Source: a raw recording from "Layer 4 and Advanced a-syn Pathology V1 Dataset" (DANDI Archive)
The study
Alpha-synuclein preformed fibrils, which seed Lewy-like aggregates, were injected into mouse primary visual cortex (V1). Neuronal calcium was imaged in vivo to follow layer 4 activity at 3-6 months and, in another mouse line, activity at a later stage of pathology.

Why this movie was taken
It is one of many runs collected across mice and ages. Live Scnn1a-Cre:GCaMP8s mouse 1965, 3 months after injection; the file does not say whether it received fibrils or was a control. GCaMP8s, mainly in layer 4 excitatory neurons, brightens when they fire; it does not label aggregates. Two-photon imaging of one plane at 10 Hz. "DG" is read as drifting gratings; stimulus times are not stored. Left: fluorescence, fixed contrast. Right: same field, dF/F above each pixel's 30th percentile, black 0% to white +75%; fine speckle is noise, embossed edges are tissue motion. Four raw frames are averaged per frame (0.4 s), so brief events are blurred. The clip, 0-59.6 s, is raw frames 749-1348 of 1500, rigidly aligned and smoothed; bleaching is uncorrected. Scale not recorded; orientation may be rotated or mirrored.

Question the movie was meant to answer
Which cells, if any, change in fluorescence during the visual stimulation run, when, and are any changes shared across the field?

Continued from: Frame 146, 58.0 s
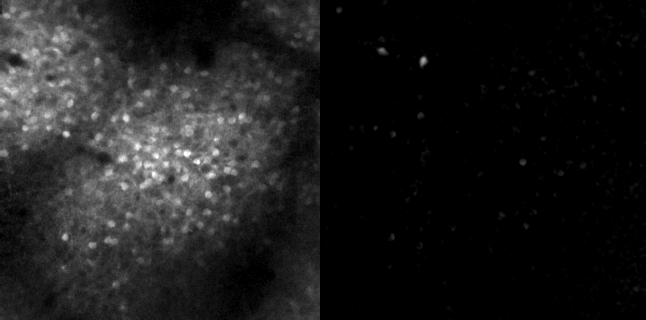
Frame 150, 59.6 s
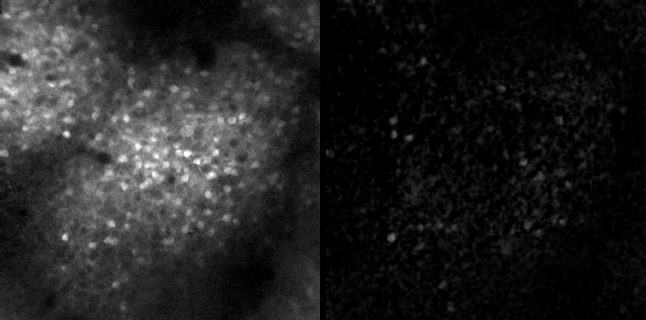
The clip ends with another small handover among layer 4 neurons, from the smaller territory to its border and the lower margin. Of the two smaller-territory somata seen at 58.0 s, one is lost by 58.4 s, too brief to be sure of, and the other fades over about a second, which fits a burst followed by calcium clearance.

A lower-margin soma peaks at 58.4 s and declines. Another, at the far end of that margin, jumps at 58.8 s, also in raw fluorescence, and remains raised at 59.6 s after the haze thins, so it is probably firing. A soma between the territories peaks at 58.8 s and fades, while its neighbour at the smaller territory's edge holds a modest signal throughout.

Across the clip, the convincing activity is sparse and staggered. Two episodes, about 12-19 s and 36-44 s, mix firing with a real shift of the imaged plane. Most other field-wide rises and falls come without a shift, so they probably include shared neuropil activity, although light changes are not excluded. Without stimulus times or treatment, neither grating tuning nor pathology can be inferred.

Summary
Layer 4 excitatory neurons receive thalamic visual input and relay it through local circuits. Firing admits calcium and brightens GCaMP8s, which fades as calcium is cleared. Over 59.6 s, activity stayed mostly sparse, with small sets of cells replacing one another. A changing group fired at 1.2-2.8 s, and a neuron at the flank of the central cluster fired briefly at 7.6 s along with its thin processes. One lower-margin neuron stayed raised from about 12 to 16.4 s, probably through repeated firing. Scattered cells rose nearly together at 31.2 s, and a larger group was bright around 40.0 s before breaking up cell by cell. Activity then moved to the smaller territory by 46.4 s, and its border cell fired intensely at 50.0-50.4 s. The clip ended with small handovers. In two episodes, about 12-19 s and 36-44 s, the tissue shifted in depth to nearly the same position, and the same somata darkened or came into view. Field-wide rises and drops at other times (for example 6.8 to 7.2 s, 23.6 s, 54.4 s) came without such a shift.

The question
The movie answers this partly. Individual neurons clearly change: the central-flank cell at 7.6 s, one marginal soma at 12-16.4 s, an isolated cell beyond the dim band around 40 s and the border cell at 50.0-50.4 s. A second marginal soma, prominent at 13-16 s and again at 36.8-40.0 s, could be made out only while the plane was shifted, so much of its change is probably refocusing. Some changes are shared by scattered cells, at 31.2 s and, less securely, at 40.0 s. Changes also spread across much of the field. Outside the two episodes the cells stayed sharp and aligned, and quiet bright somata changed less than neuropil, so a purely uniform change of light does not fit well and shared neuropil activity is likely; some change of light remains possible. Similar swings occur in other runs from this mouse and in another mouse. Clipping below baseline hides weaker cells. Without stimulus times or treatment, the movie cannot show grating tuning or an effect of pathology.

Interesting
1. Many of the brightest central somata showed little dF/F at 0 s. They may carry more indicator, have high resting calcium or fire tonically, which a percentile baseline would hide. The pattern is moderately certain, its cause unknown. Lifetime imaging with a suitable calcium sensor, or targeted recordings, could distinguish these.

2. Some cells stayed raised for about 4 s, while others faded in about 1 s. This could reflect stimulus duration, adaptation or different cell types. I am fairly confident that durations differ, less so about their cause. Stimulus-aligned repeats with spike inference and cell-attached recording would test it.

3. The two territories sometimes dimmed or brightened separately, as when the smaller one sank smoothly from 28.0 s and recovered by 29.2 s with its cells still sharp. Local neuropil activity or changing blood absorption from vessel dilation is possible, and tilt is less likely. Confidence is low. A calcium-insensitive red reference, fast volumetric imaging, vessel-diameter measurements and running and pupil records would separate these, and would show whether running caused the two shifts in depth.

